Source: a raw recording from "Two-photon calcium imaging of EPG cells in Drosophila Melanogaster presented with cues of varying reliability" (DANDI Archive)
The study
The authors image EPG neurons, the head-direction (compass) cells of the Drosophila central complex, in head-fixed flies walking on an air-supported ball with visual and/or wind cues. They ask how cue reliability shapes the head-direction signal, and how cues are combined and learned.

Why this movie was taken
It is one of many recordings, not chosen for what it shows, and may be uneventful. An adult female (fly 68, 60D05/GCaMP7f) sees a bright stripe rotating in open loop, independent of her turns; its speed, direction and position are not recorded. GCaMP7f brightens with calcium, a proxy for activity. The protocerebral bridge, a handlebar-shaped row of glomeruli, runs across the frame; each half maps the full circle of directions. Top: fluorescence, mean of 12 planes, so depth is lost. Bottom: rise above each pixel's 20th percentile in this clip, more smoothed; leftover brain movement also shows there. 138 frames, 0 to 29.88 s, about 0.22 s apart, each averaging 2 volumes; rotated 90 degrees, possibly mirrored, motion-corrected, fixed contrast. No scale. Cumulative heading on the ball: near 0° at 0 s, -53° at 4 s, steady near 3° from 6 to 12 s, 31° at 13 s, then irregular turning to -122° at 27 s.

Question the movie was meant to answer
Where along the bridge is EPG activity, and does its position or strength change over time while the stripe rotates and the fly turns or stays still?

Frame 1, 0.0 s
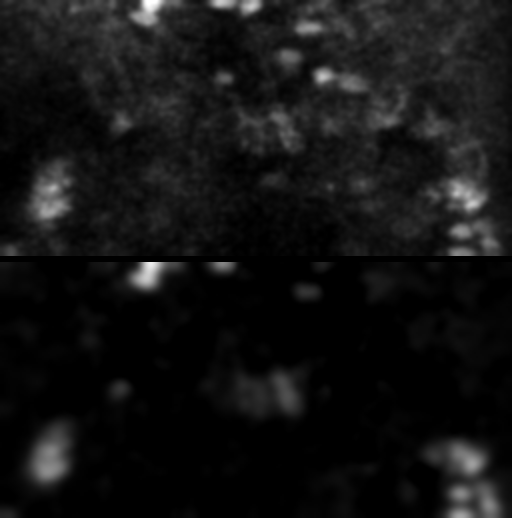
The EPG neurons are the fly's compass cells. Each takes input in one wedge of the ring-shaped ellipsoid body and sends an axon to a glomerulus of the protocerebral bridge. In other work, local excitation and broad inhibition, the latter largely through Δ7 neurons in the bridge, confine activity to one "bump". Turning signals shift the bump and visual inputs anchor it. Each half of the bridge repeats the circle, so one heading appears as two active zones, one per half. Here the stripe rotates regardless of the fly's turns, setting visual input against self-motion: the bump could follow the stripe, follow the fly's turns, or drift and weaken.

At this moment EPG calcium is raised in the outermost glomeruli on both sides and, more weakly, in a pair beside the midline, while the glomeruli between stay near their low baseline. Four zones need not mean several headings. The outer and inner ends of each half represent neighbouring directions, so this pattern fits a single bump straddling the map's wrap point. The compact round spots above the bridge and below one lateral end are probably EPG cell bodies, some of them also elevated. With heading near 0° and stripe position unknown, one frame cannot show which cue sets the bump.

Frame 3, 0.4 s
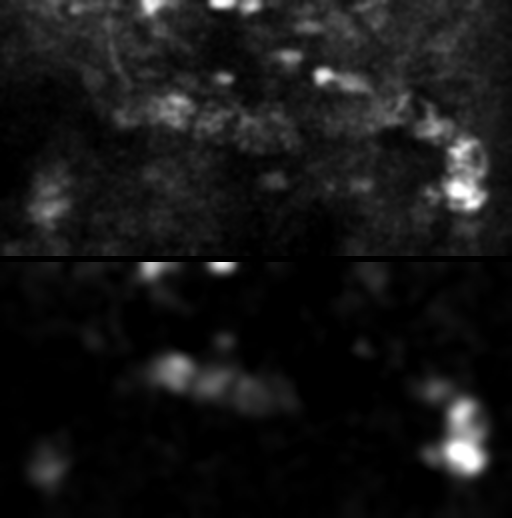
The single bump is probably rotating around the compass ring. In the half whose lateral end is now strongest, EPG calcium first intensifies in the outermost glomerulus, then recruits the next ones toward the midline. In the other half, it spreads from the midline outward, peaking a few glomeruli away, while that half's outer end fades. Because both zones shift the same way along the bridge, as expected for two copies of one circular map, this supports the wrap-point reading.

Local excitation probably recruits EPG cells on the leading side while inhibition quiets the trailing side, with slow GCaMP decay broadening the zones. A shift of about one or two glomeruli, very roughly 45° each, in 0.4 s is fast, but a brief turn or stripe motion could each drive it.

The spots below the lateral end vanished within 0.2 s, too abruptly for calcium decay, so their earlier "elevation" was probably brain movement.

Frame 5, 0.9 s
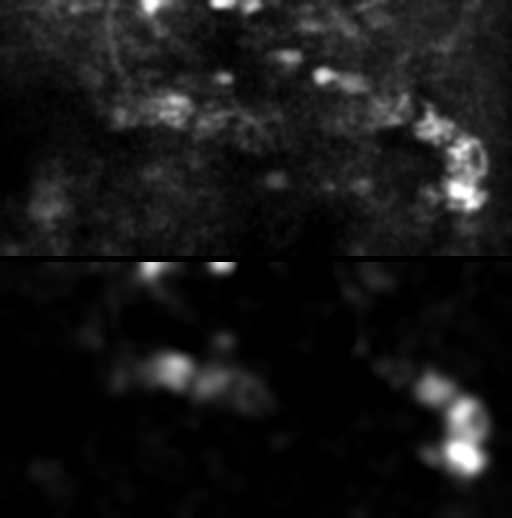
The bump continues in the same direction around the compass ring but appears to be slowing. In the strong lateral half, EPG axons in the third glomerulus from the outer end brighten clearly by 0.7 s and then level off or dim slightly, with only a faint rise in the next glomerulus toward the midline. In the other half, the midline glomeruli and the lateral end both fall toward baseline, while the peak stays in the same glomerulus and a faint rise begins just lateral to it.

So the trailing side is clearing, probably because those EPG cells have lost excitatory drive or are being inhibited, while GCaMP lags behind their firing. The outermost glomerulus of the strong half stays brightest, although it belongs to the trailing side; slow calcium decay or more indicator there could bias the apparent peak. The fly's heading falls to -53° by 4 s, so an early turn could contribute, but stripe motion remains equally possible.

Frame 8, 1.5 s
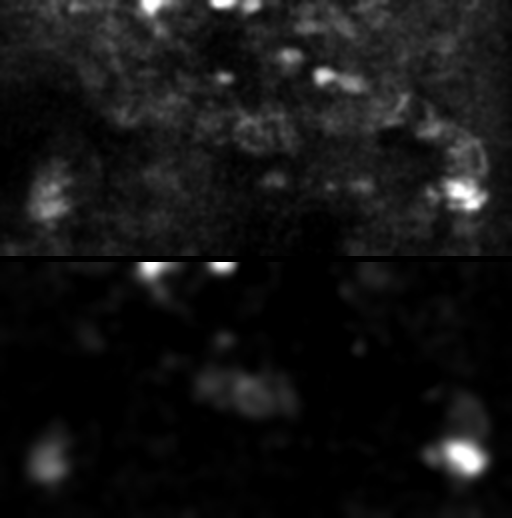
The EPG bump has reversed and is moving back toward the map's wrap point. In the strong lateral half, calcium falls first in the third glomerulus and then in the second, leaving the outermost one dominant. In the other half, the peak retreats about two glomeruli to the midline while that half's lateral end re-brightens step by step. This restores much of the 0 s pattern, and the matched shift in both halves argues for one bump moving backward rather than simple fading. The slowing noted at 0.9 s was probably the turnaround.

The neighbouring glomeruli clear within about 0.6 s, so slow GCaMP decay alone cannot keep the outermost one bright. Its EPG axons are probably still being driven, with high indicator level a possible contributor.

A stripe turning steadily in one direction would carry a fully captured bump onward, not back. A stripe too fast to be followed could still pull the bump first one way and then the other, and a turn by the fly, internal drift or a restoring pull from stored heading could also reverse it. Stripe and moment-to-moment heading are unavailable here.

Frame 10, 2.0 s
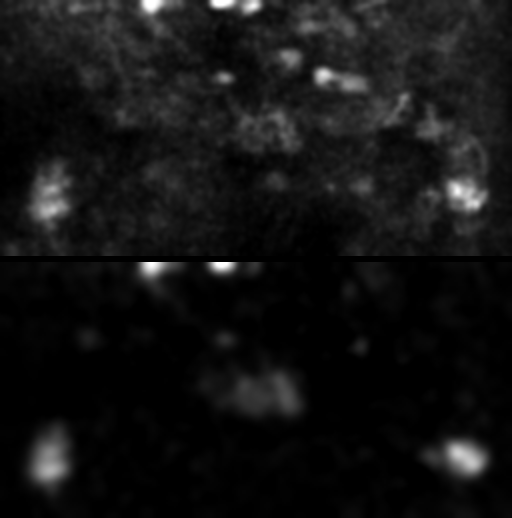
The EPG bump completes its first out-and-back swing: about 2.0 s after the start it is again on the map's wrap point. In the strong lateral half, the second glomerulus clears to baseline by 1.7 s, then the outermost one dims at 2.0 s, while the same half's innermost glomerulus brightens at the midline. In the other half, activity drains from the glomeruli near the midline as the lateral end strengthens and extends slightly inward. Each half therefore loses calcium at one end while gaining it at the other, as expected when one bump moves back across the seam of a circular map.

EPG activity is thus being handed on rather than lost: cells on the new leading side are probably being excited as trailing ones are inhibited. The outermost glomerulus now dims, so its brightness does not come from indicator level alone.

The opposite lateral end and the innermost glomerulus have regained almost exactly their 0 s levels, so the bump has come back to its starting point and not yet gone beyond it. That fits a transient pull followed by restoration, by the stripe, a turn or stored heading, and gives no evidence of sustained rotation.

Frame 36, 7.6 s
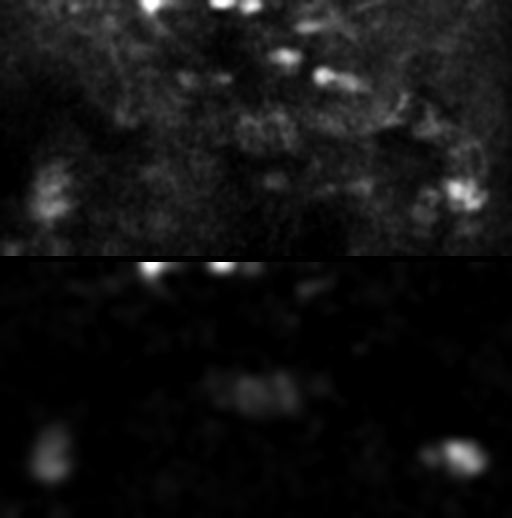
The compass bump swings out and back about every 2 s, so the system is cycling around the wrap point rather than rotating steadily. A weak swing peaks at 2.4 s. From 2.6 to 4.1 s the bump leans the other way: medial glomeruli of the strong lateral half light up, its outermost glomerulus fades to about a quarter by 3.9 s, and the opposite lateral end reaches its strongest signal so far. A large swing follows. By 4.4-4.8 s EPG activity fills the three outermost glomeruli of the strong half and middle glomeruli of the other, then retreats to the wrap point by 5.9 s. Another peaks at 6.5-6.8 s and is back, more weakly, by 7.6 s. Both halves retrace their steps each time, without a full turn of the circle.

The lean comes as the fly turns to -53°, and the large swing as it turns back at 4-5 s, so self-motion may contribute to both. The ball heading stays near 3° from 6 s, so a sustained turn is unlikely to have driven the last swing.

A beat that continues through turning and rest suggests a recurring outside pull, perhaps the stripe, opposed by stored heading; without stripe position these remain guesses.

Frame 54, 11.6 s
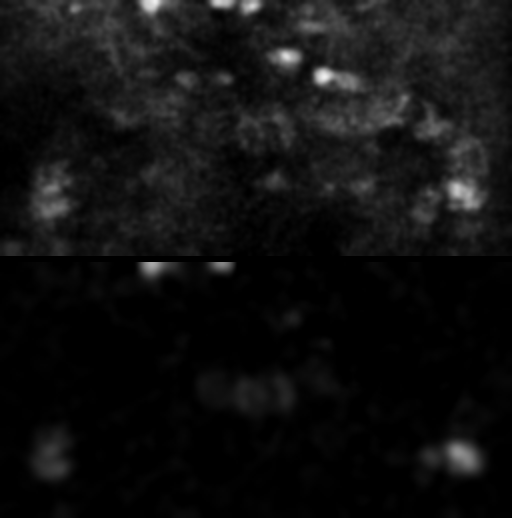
The compass bump makes two more out-and-back swings while the fly holds its heading, and by 11.6 s the EPG cells are back in the wrap-point pattern of 7.6 s, about a third weaker. The first swing is small: calcium reaches the second and third glomeruli of the strong half faintly at 8.3-8.7 s. Activity then leans slightly the opposite way at 9.8 s, with the strong half's lateral end dimming. In the second, at 10.3-10.5 s, calcium spreads through the outermost three glomeruli of that half and peaks a few glomeruli from the midline in the other, whose lateral end falls to near baseline. Its outward move takes about 0.5 s and the return about 1 s.

This was not purely a neighbour-to-neighbour handoff. More medial glomeruli of the strong half rise faintly from 10.0 s, together with the second and before the third, so the bump probably broadened as it moved, perhaps because inhibition briefly loosened.

From 7.6 to 9.8 s the summed EPG signal is only about half that of the first 2 s. In other work EPG bump amplitude grows with turning speed, partly through dopamine [PMC9729112], so rest probably lowers it. Returns still come about 2 s apart with heading near 3°, which makes random drift or turning less likely than a recurring visual pull, although stripe position is unrecorded.

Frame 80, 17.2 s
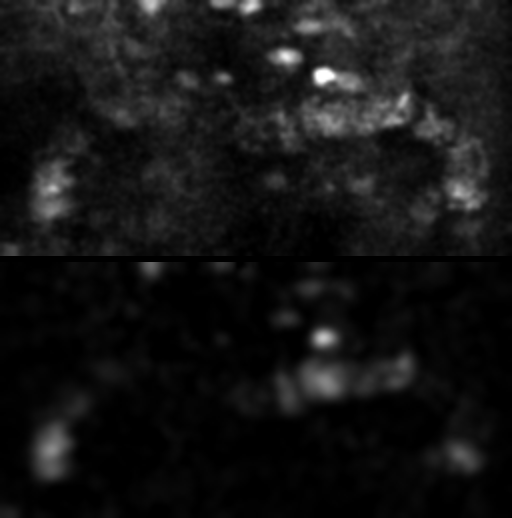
The EPG bump has carried on around the compass ring and now swings out from the opposite side, stronger than at 11.6 s. One more early-style swing reaches the strong half's outer glomeruli at 12.2-12.9 s and returns by 13.5 s. The next does not turn back. By 14.4 s activity fills middle glomeruli of both halves, and by 15.5 s it reaches the lateral end of one half and the medial glomeruli of the other, moving the same way throughout: in effect one full circuit in about 2 s. At 14.0-14.2 s one half shows two lobes, so part of the passage may be a handover rather than smooth travel.

From 15.5 s the half that now dominates at its lateral end hands activity inward, peaking in middle-to-medial glomeruli by 16.6 s. In the opposite half, calcium spreads from medial glomeruli to the lateral end while the medial ones dim. By 17.2 s both zones have largely retraced, to about one glomerulus beyond the wrap point.

The ball heading swings from 27° to -41° between 14 and 16 s, so self-motion probably helped tip the bump over; in other work turning raises bump amplitude [PMC9729112]. The beat nevertheless stays near 2 s, which favours a shared outside drive. A soma above the active medial glomeruli brightens from about 12.6 s, so it may belong to an EPG cell recruited there.

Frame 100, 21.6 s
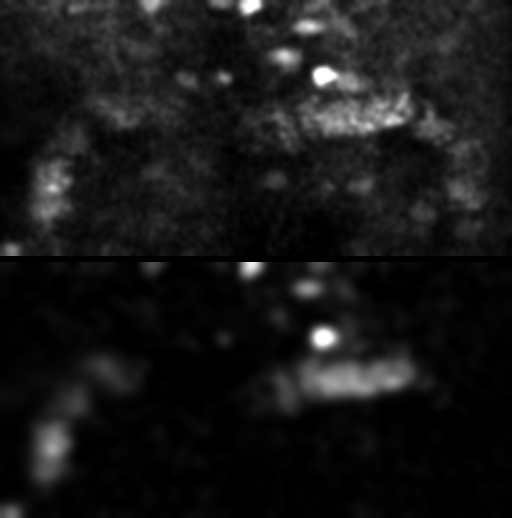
The compass bump keeps its beat of just under 2 s, making two matched out-and-back excursions and starting a third by 21.6 s. EPG activity leaves the lateral end of the half that dominates there at 17.9-18.1 s, fills middle glomeruli of both halves at 18.3-18.8 s, and returns by 19.4 s. It leaves again from 19.6 s, moving toward middle glomeruli in that half and from medial to more lateral glomeruli in the other. The bump is broad at 20.1 s, then narrows around a stronger peak at 20.3 s, as if inhibition were catching up with the newly excited cells; lingering GCaMP signal could also contribute. It has largely returned by 21.2-21.4 s. The opposite lateral end rises faintly in the first excursion but stays near baseline in the second.

At 21.6 s both zones shift outward again. Departures near 17.9, 19.6 and 21.6 s fit one pull per regular stripe pass. Heading, sampled once a second, swings about 30° near 18 s but stays within about 7° from 19 to 21 s, so turning does not obviously pace the beat.

The elevated soma keeps brightening overall but dips at each return, near 17.7, 19.4 and 21.4 s, and rises with each outward move. It therefore follows the middle glomeruli, which supports its being an EPG cell body.

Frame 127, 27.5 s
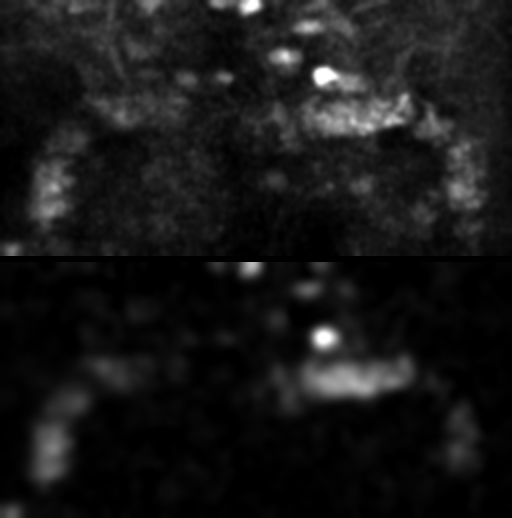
The compass bump is in nearly the same state as at 21.6 s: broad, offset from the wrap point and starting outward again. The system is still cycling and has not settled on a new position, even though the fly's ball heading has moved from about -37° to -122°.

The EPG bump has made three more matched excursions, farthest out at 22.3-22.7, 24.2 and 26.2 s, and has returned at 23.3-23.6, 25.3 and 27.3 s. Each time, activity leaves one lateral end for middle-to-medial glomeruli, while in the other half it moves from medial toward lateral ones. Summed calcium is highest near the far point and lowest near the return, so the bump intensifies while displaced; phasic drive from a turn or the stripe could explain this. After the last return, medial glomeruli dim at 27.0-27.3 s.

By 27.5 s the two outermost glomeruli of the opposite half rise faintly before the glomerulus next to them does. This skips a neighbour, so the EPG population is probably briefly broadened, as at 10.0 s.

The excursions stay just under 2 s apart while heading drifts steadily one way, and the return point hardly moves. A regular outside drive, perhaps the stripe, therefore explains the beat better than the fly's turning does.

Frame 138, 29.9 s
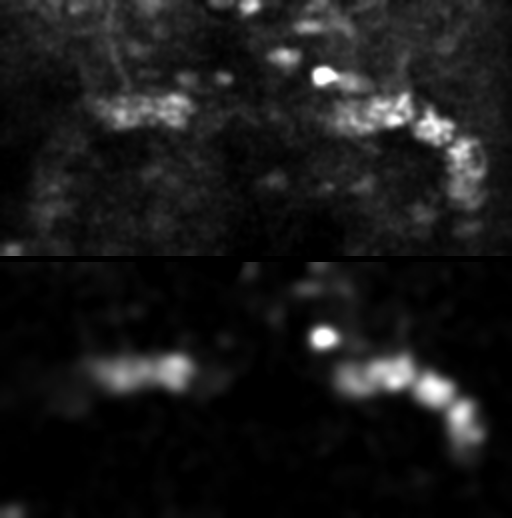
The compass bump makes one more full out-and-back excursion and starts another, so the clip ends with it displaced. From 27.5 to 27.9 s, EPG activity leaves the lateral end of one half for medial-to-middle glomeruli, while in the other it spreads from medial glomeruli laterally. Both zones retreat more slowly, reaching the starting end of the path at 29.0 s, then move out again by 29.9 s, when the summed EPG signal is the highest of the clip.

Returns near 25.3, 27.3 and 29.0 s continue the rhythm of just under 2 s, which strengthens the case for a periodic drive such as the stripe. A stripe that fully controlled the bump should carry it around the circle. One too fast to be followed would instead tug it forward and back, with self-motion or stored heading probably cancelling the net drift; rhythmic turning by the fly remains possible but is not seen in the once-a-second heading.

Calcium is again weaker near the return point (29.0 s) than when displaced. At 29.4 s the second glomerulus from the far lateral end is already about as bright as the third, while the outermost stays dim, suggesting that activity again broadens rather than passing strictly from neighbour to neighbour, although indicator level may contribute.

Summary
EPG compass neurons hold heading as one bump of activity around a ring. The bridge carries two copies, so matched shifts in both halves indicate a single moving bump. Throughout the clip the bump swings out and back about every 1.93 s (15 cycles in 29 s). Until 13.5 s it returns near the map's wrap point (both lateral ends plus the midline; 0, 2.0, 5.9, 7.6, 9.8 and 11.6 s), with swings peaking near 0.7, 2.4, 4.8, 6.8, 8.5, 10.5 and 12.2 s. From 2.6 to 4.1 s it also leaned the opposite way, into medial glomeruli, as heading went toward -53°. Between 13.5 and 15.5 s, as the fly began turning again, activity did not turn back but passed on around the circle once, with a broad, partly two-lobed stage. Afterwards the bump swung from the other side, farther, returning about one glomerulus off the wrap point (far points 16.6, 18.3, 20.3, 22.3, 24.2, 26.2 and 27.9 s), and the clip ends with it displaced. Probably the rotating stripe repeatedly pulled the bump while self-motion or stored heading restored it. Local excitation and broad inhibition would keep it mostly single, though it sometimes broadened.

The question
Largely answered for position and strength. EPG activity is at the wrap point at 0, 2.0 and 7.6 s, broad and offset at 21.6 s, and strong in middle glomeruli of both halves at 29.9 s. The bump kept swinging while ball heading stayed near 3° (6-12 s), so turning is not required. Summed signal fell to about half its starting level at 7.6-9.8 s in the still fly, and recovered to slightly above it once turning resumed, although single glomeruli were as bright early as late. In other work bump amplitude grows with turning speed [PMC9729112]. The movie cannot prove that the stripe drove the bump, because stripe position and speed are unrecorded, and I saw no clear fixed relation to heading.

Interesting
1. The bump follows a clock of about 1.93 s. The same rhythm appears in another open-loop clip of this fly and in a different fly whose heading did not change for 21 s, while another open-loop clip cycles in about 11.6 s and a resting fly with a closed-loop stripe shows no such beat. This favours a fast stripe over turning. Fairly sure; test by changing stripe speed, or in darkness. Outward moves take about 0.8 s and returns about 1.1 s; GCaMP decay may contribute.

2. One soma may report both slow and cycle-by-cycle activity. It brightens from about 12.6 s, saturates the display by about 20 s, rose faintly at 2.7-5 s when the medial glomeruli were active, and later dips at each return of the bump. Two somata bright early are dim late. This supports EPG identity. Moderately sure; trace single labelled cells with an unsaturated display.

3. The swing changed side without missing a beat. After the circuit at 13.5-15.5 s the bump leaves its return point in the opposite direction, yet returns stay just under 2 s apart. A turn of the fly may have tipped the balance between stripe and stored heading. Unsure; test by recording stripe position with fast heading.

